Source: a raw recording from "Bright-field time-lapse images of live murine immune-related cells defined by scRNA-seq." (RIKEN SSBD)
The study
The depositors filmed single live mouse cells without labels, then isolated each with an automated cell picker and profiled it by single-cell RNA sequencing, which gave its type. One set covers three cell lines (T cell, leukemia, hematopoietic progenitor); the other, which includes this file, covers primary peripheral blood mononuclear cells (CD4+ T, CD8+ T and B cells).

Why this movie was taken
It is one recording of many, made to pair a cell's appearance over time with its sequencing-defined type; it was not chosen for any event. The caption gives this cell as a primary B cell. No treatment, stimulus or control is recorded; medium, temperature and substrate are unknown. Single panel, greyscale transmitted light, 20x objective, one focal plane; brightness is optical contrast and depends on focus, not a reporter. 30 frames, 1 min apart, 0 to 29 min. The field is a 32 x 32 µm crop, enlarged 4x (bicubic) to 0.08 µm per pixel, with fixed contrast and no averaging. The crop appears to be re-centred on the cell in each frame (inferred), so travel cannot be measured and background objects may shift. Any other cell is of unknown type.

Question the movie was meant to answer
What do the outline, size and internal bright-field texture of this B cell look like over 29 min, and do they change?

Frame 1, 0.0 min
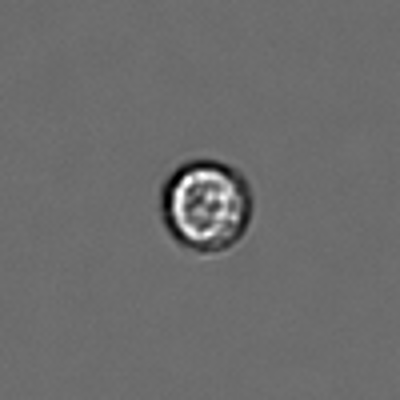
This is a single mouse B lymphocyte, known from its sequenced transcriptome rather than from its appearance. Circulating B cells are mostly quiescent: a nucleus rich in condensed chromatin nearly fills the cell, and a thin shell of cytoplasm holds a few mitochondria, the centrosome and a small Golgi. Beneath the membrane, the actin cortex keeps the cell round under tension and carries microvilli too fine to resolve here. When antigen engages the B-cell receptor, or chemokine or adhesion cues arrive, that cortex can remodel so the cell spreads or polarises; growth into a blast takes many hours. With no stimulus recorded, the movie asks how stable the cell's outline, size and texture are over half an hour.

At the start the cell is rounded and apparently unspread, about 7 µm across, as expected for a small resting lymphocyte. Its smooth margin shows no lamellipodium, uropod or bleb, so the cortex appears evenly tensioned. The mottled interior probably reflects clumped chromatin in a nucleus set off-centre, leaving a wider cytoplasmic pocket on one side, where small granular features may be mitochondria or other organelles. The strong rim is partly refraction at this focus, so it cannot be read as membrane or nuclear envelope thickness. The intact, sharply refractile outline suggests a viable cell, though one frame cannot prove it.

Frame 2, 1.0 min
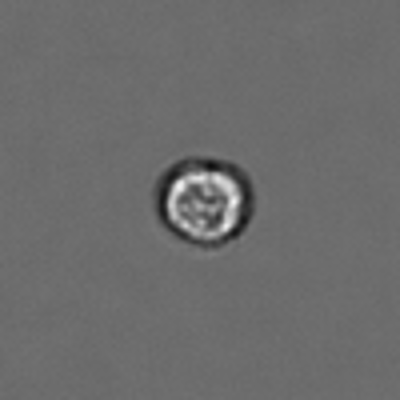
The B cell is on the move: within the first minute it travels about 11 µm, one and a half cell diameters, relative to the faint static background of the dish. It does so without spreading or polarising. Its outline goes from nearly circular to slightly broader and faintly angular, its mean diameter stays near 7.5 µm, and no lamellipodium, uropod or bleb appears. A lymphocyte that crawls normally extends a front and trails a uropod, so a round cell covering this distance is probably being carried or rolled along the substrate; one interval cannot settle that. Actomyosin in a lymphocyte's cortex turns over in seconds to tens of seconds, so small local differences in tension could still add to the shape change.

The wider granular pocket seen beside the nucleus is no longer distinct, and the mottled interior now sits more centrally inside a more complete bright ring. Most simply, the cell has rolled as it travelled, so the pocket now lies above or below the nucleus. Organelles moving around the nucleus, or the nucleus itself turning, are alternatives. The rim contrast has also softened, so focus may contribute, and the new mottling should not be read as chromatin reorganisation.

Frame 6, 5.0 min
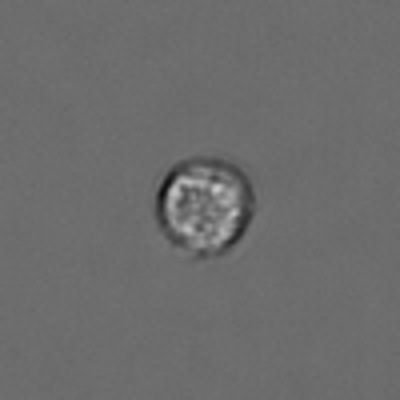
The B cell keeps travelling along one heading, at about 11-12 µm/min with a slower step of 5 µm between 3 and 4 min, while its shape shifts without settling into a spread or polarised form. The outline broadens at 2 min, rounds up at 3 min, lengthens along a different axis at 4 min and is nearly round again at 5 min, about 8 µm across. In mouse lymph nodes, B cells crawl at about 8 µm/min (PMC9627044), so speed alone does not exclude active migration. The absence of a front or uropod favours passive drift with rolling, and a slightly non-spherical cell that rolls would give these changing long axes. Local shifts in cortical actomyosin tension may add to them. The small size differences are reversible and do not show growth or swelling.

A paler, granular zone beside the nuclear region shows at 2 min, is indistinct at 3-4 min and returns at 5 min. This fits a persistent cytoplasmic pocket carried in and out of view as the cell turns. The rim weakens at 2 and 5 min, so height or focus probably contributes, and the finer mottling at 5 min is not evidence of chromatin decondensation. A faint irregularity on the lower margin could be a small protrusion, but one frame cannot establish that.

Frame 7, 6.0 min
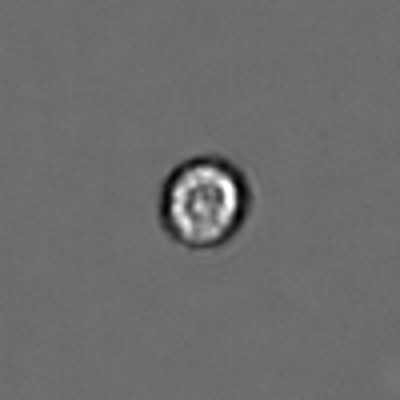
The B cell returns to a compact, slightly oval form about 7.5 µm across after moving another 15 µm on the same heading, so the broader outline at 5 min was temporary and not the start of spreading. A cell flattening onto its substrate would be expected to slow, and this one does not. Rolling onto a different side, or rising slightly relative to the focal plane, would restore the darker, more continuous rim and the bright band inside it, and could account for the smaller apparent width. A cortex pulling evenly inward could do much the same, so real volume loss is not supported.

The pale zone beside the nuclear region is again indistinct, and the interior now shows a darker mottled centre. This fits the earlier pattern of rolling or focus change; it does not show chromatin condensing within a minute. The faint irregularity on the lower margin has gone, so it was at most a short-lived protrusion. A slight corner on the opposite flank is too small to call one.

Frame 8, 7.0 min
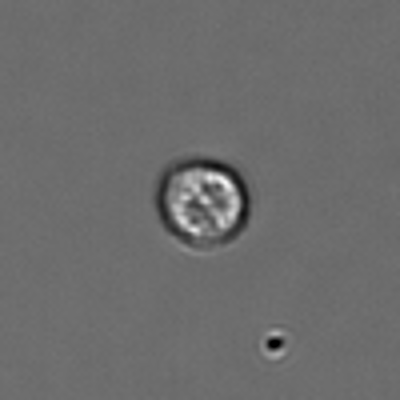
The B cell travels on at about 13 µm/min, compact and unspread, changing from a slight oval to nearly round at about 7.5 µm across. The slight corner on its flank has gone, which supports a passing irregularity in the cortex or a change of view as the cell turns, not a growing protrusion.

Inside, a narrow, paler zone returns along one side, while the central mottling resolves into several darker patches separated by brighter strands. These patches may be clumped heterochromatin, typical of resting lymphocytes, but without a DNA label overlying organelles could contribute. With the rim thinner and fainter along the lower side, rolling or a height change probably explains the new pattern better than chromatin moving within a minute.

A dense particle of 1-1.5 µm now lies about 8 µm beyond the cell's edge, ahead of it on its path. The cell has probably approached a platelet or debris already lying on the dish, since its own travel in one minute exceeds that distance. Nothing shows that the B cell released it or responds to it.

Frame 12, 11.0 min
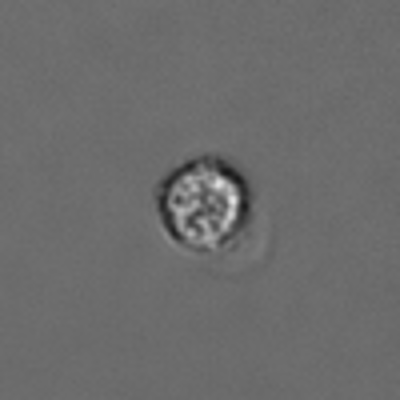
The B cell rolls or drifts past the dense particle without responding to it. The particle lay ahead of the cell at 7 min; at 8 min a dark spot shows inside the cell's margin about where the particle should then lie, and by 9 min the particle is well behind. It shifts as the static background does, about 14 µm/min, so it was lying on the dish while the cell moved over or beside it. The cell does not pause, extend a process or carry the particle along, so nothing suggests capture or uptake. From 8 to 10 min it stays compact, about 7.5 µm across, ending as a smooth oval with a thick rim.

At 11 min a very faint, rounded contour extends 2-3 µm beyond the cell, on the side toward which it is travelling. A bleb would be expected to draw fluid from the body, yet the body keeps its size. The contour is a smooth arc of cell-like curvature with almost no contents. Because the surrounding field also begins to change in brightness and grain here, a second, weakly weighted exposure of the moving cell is at least as likely, as where two image tiles are blended. The granular interior and uneven margin at 11 min may partly come from that overlap, so they are not evidence of injury or lysis.

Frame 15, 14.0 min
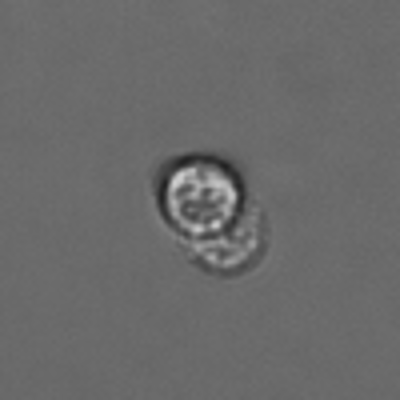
The lobe is more likely a second image of the same travelling B cell than a protrusion filling with cytoplasm. The cell continues at about 12-16 µm/min. The second outline lies about 3.5 µm ahead along its heading by 13-14 min, roughly the distance it covers in 15 seconds. The outline is faint at 12 min, defined at 13 min and contains granules by 14 min, and all of these features strengthen together while its reach hardly changes. A filling bleb should instead swell, or gain granules after its edge. Over the same minutes the surrounding field darkens and its grain changes, as expected where two tiles taken seconds apart are blended; blending of tile overlaps is standard in stitched mosaics (PMC5504007).

The body, about 7 µm across, keeps a smooth, strong rim and its dark nuclear clumps, so it has not supplied volume to a protrusion and shows no sign of injury. Blebs in other cells typically retract within 1-2 min (PMC4632591), which also fits poorly. A second cell travelling in contact with the B cell, or a front extended by a polarising lymphocyte, remains possible; no separation is visible.

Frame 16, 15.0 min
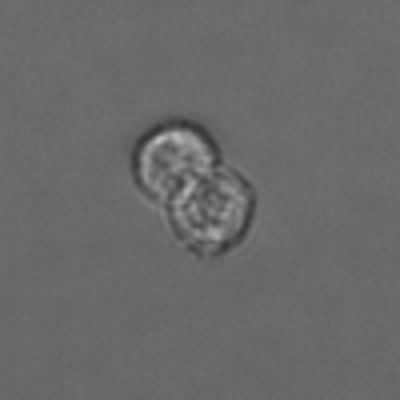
The B cell now appears as two overlapping round bodies, each about 7 µm across, most likely one cell imaged twice as it travels. Their centres lie about 4.5 µm apart along the cell's heading, a distance it covers in about 15-20 seconds at its present pace. Each body has a rim and mottled interior, but both are much weaker than the single cell was at 10 min, and each can be seen through the other. Two real cells side by side should each keep full contrast, whereas a blend of two exposures divides it between them.

A bleb is excluded by the size of the second body. Division is unlikely because no mitotic figure or cleavage furrow appeared, and daughters would share the original volume. A neighbour carried along in contact cannot be ruled out from this frame alone, but it would have to move at the same speed and appear gradually just where the background changes. On the double-image reading there is no cell-cell contact, and the sequenced B cell has not been exchanged for another.

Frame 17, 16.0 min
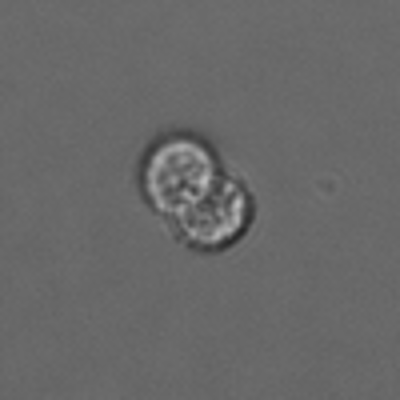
The B cell continues at about 15 µm/min, and its two images overlap more, with centres closing from about 4.5 to 3.6 µm. On the double-exposure reading, this means only that the cell moved a little less between the two exposures. It does not show a pair pulling together by adhesion. Both outlines remain rounded and about 7 µm across, with no flattening where they cross, so nothing indicates an immune synapse or other spreading contact.

The leading image has gained a thicker dark rim and a brighter inner band, while the trailing one keeps its own. The contrast is shared almost equally, and each is still weaker than a single cell was earlier. The first body's inner band runs almost unbroken through the overlap, as expected if the two pictures are added together, though two cells lying one above the other could look similar. The altered mottling is the sum of two textures and does not show organelle or chromatin rearrangement.

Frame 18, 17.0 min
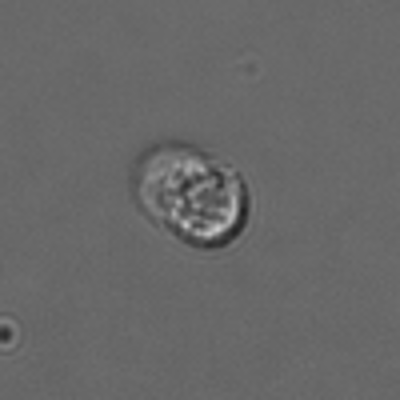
The B cell is still travelling, about 11 µm in the last minute, and the balance between its two images has tipped toward the leading one. The trailing body is now pale with a faint rim, while the leading body holds most of the contrast. At 13-14 min the balance was the reverse. One body gaining what the other loses suits a cell crossing a blended seam between two exposures better than one cell settling or flattening beneath another, which need not involve its partner.

The outlines remain about 3-4 µm apart along the heading, and the cleft between them largely smooths out except for a small notch. Fusion or engulfment is not supported, because two contours can still be traced and neither deforms. The coarse strands inside are probably two superimposed textures, so they do not show chromatin or organelle change. A real neighbour leaving the focal plane remains a weaker alternative.

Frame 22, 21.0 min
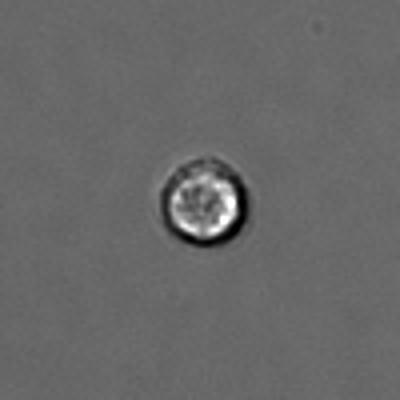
The B cell stops. It covers about 10-15 µm in each minute to 20 min, then moves less than 1 µm between 20 and 21 min. It may have attached to the substrate, lodged against something, or left whatever flow or slope was carrying it. Its outline stays round, so there is no spreading of the kind that follows strong adhesion or antigen contact.

The second image fades out before the halt. At 18 min the trailing body is a pale lobe about 4.8 µm behind the leading one; by 19 min only a faint arc remains, and from 20 min there is a single outline. The trailing image is lost just as the background settles at a new brightness and grain. This mirrors the faint entry of the leading image at 11-12 min and supports one B cell crossing a blended seam. One cell sliding under another, or contraction of a large protrusion, would not explain the matching change in the background.

At 21 min the cell is about 7 µm across with a thick rim and bright inner band, as at 10 min. The smooth, intact outline gives no sign of lysis. The rim is darker on the side that had been leading, but it was already so while the cell moved, so illumination or focus explains this better than polarity.

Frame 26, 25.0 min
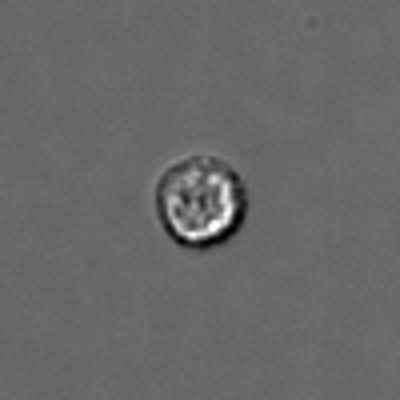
The B cell stays where it stopped, within about 1 µm from minute to minute, and its interior is now far steadier than while it travelled. The same pattern of dark patches can be followed from 22 to 25 min, whereas before the halt it changed markedly every minute. This is what would be expected if the earlier changes came mostly from rolling and the cell is now held in one orientation, perhaps by weak attachment. Nuclear rotation and organelle shuffling must also be modest here.

The compact, unspread outline, about 7-7.5 µm across, still undergoes small, reversible changes. It becomes slightly broader and more angular at 23 min, with a narrow pale zone along the trailing flank. A shallow notch appears beside that flank at 24 min and has largely smoothed out by 25 min. Because the cell is neither travelling nor visibly turning, local shifts in cortical actomyosin tension now explain these better than rolling does, although a slight rocking could contribute.

A single contour persists, consistent with one cell throughout. A tiny spot at the margin at 24 min has gone by 25 min and does not establish vesicle release.

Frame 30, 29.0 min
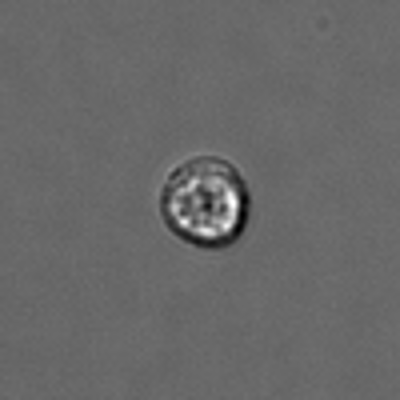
The B cell ends the recording stationary, intact and unspread, about 7.3 µm across, with its cortex still apparently holding a rounded shape. At 26 min one side rises briefly into a blunt, pale shoulder, but by 27 min the outline is round again. With the cell held in place, a passing dip in local cortical tension is the simplest explanation; no sustained protrusion follows, and no front develops that could restart movement.

At 28-29 min a pale, granular crescent 1-1.5 µm wide lies between the outer rim and an off-centre inner ring around the dark clumps. It occupies the flank that was already pale at 21-23 min, and the internal pattern stays recognisable throughout, so the crescent is probably a cytoplasmic pocket beside an eccentric nucleus that has kept its place, seen more clearly now. It resembles the pocket at 0 min. In a polarised lymphocyte the centrosome and Golgi gather at such a pocket, but nothing here labels them, and uneven illumination could exaggerate the asymmetry.

Over the last ten minutes outline and texture fluctuate reversibly while apparent size stays nearly constant. Nothing indicates growth, stable polarisation or lysis, consistent with a quiescent lymphocyte, though shape alone cannot prove quiescence.

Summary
A circulating B lymphocyte is mostly nucleus wrapped in thin cytoplasm, and a tensioned actomyosin cortex keeps it round. Here the B cell is round and unspread, about 7.3 µm across, yet it travels for the first 20 min: 5-20 µm/min, roughly 250 µm in all, on a nearly constant heading. It shows no front or uropod, and its interior changes every minute, so it is probably drifting and rolling over the dish. At 8 min it passes a stationary particle without responding. At 20 min it stops, and its internal pattern then stays recognisable to the end, apart from small notches and shoulders of the outline.

From 11 to 19 min the cell appears doubled. The second outline lies 3-5 µm ahead along the path; it strengthens as the first fades, while the background changes brightness and grain. This is most likely one moving cell recorded twice where two image tiles are blended, not a bleb, a division or a neighbour. No lysis, division or lasting polarisation is visible.

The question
The movie answers it well outside 11-19 min. The B cell has a rounded, smooth to slightly angular outline, a mean diameter of 7.1-8.0 µm, and a mottled interior with dark patches that may be clumped chromatin. Size shows no lasting trend. Texture changes strongly while the cell travels (0-20 min) and little once it halts (20-29 min), so much of the early change is probably a change of view.

Frames at 11-19 min should not be used to measure outline or texture, because they probably superimpose two views. One focal plane cannot give volume, and only a tracked original mosaic could confirm that one cell is followed throughout.

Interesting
1. A round B cell travels faster than the roughly 8 µm/min reported for mouse B cells crawling in lymph nodes (PMC9627044). Other recordings in this set drift in the same general direction, which favours flow or a tilted surface over crawling. Confidence in passive transport is moderate. Inert beads or fixed cells in the same well would drift alike if it is passive.

2. The halt at 20 min coincides with a steady interior. Attachment by integrins, lodging against an obstacle or a loss of flow could each hold the cell. Confidence is high for the halt, low for its cause. Interference reflection imaging would show whether the membrane adheres, and integrin blockade whether that contact matters. Once the cell is still, the brief notch at 24 min and shoulder at 26 min are better candidates for cortical activity than the earlier shape changes; imaging every few seconds with myosin or actin inhibitors would test this.

3. The doubling at 11-19 min mimics a bleb, a dividing cell or a cell pair. Confidence in a blended double exposure is high but not complete. The unstitched tiles with their acquisition times would settle it: each should contain one B cell, displaced by the distance travelled between exposures.

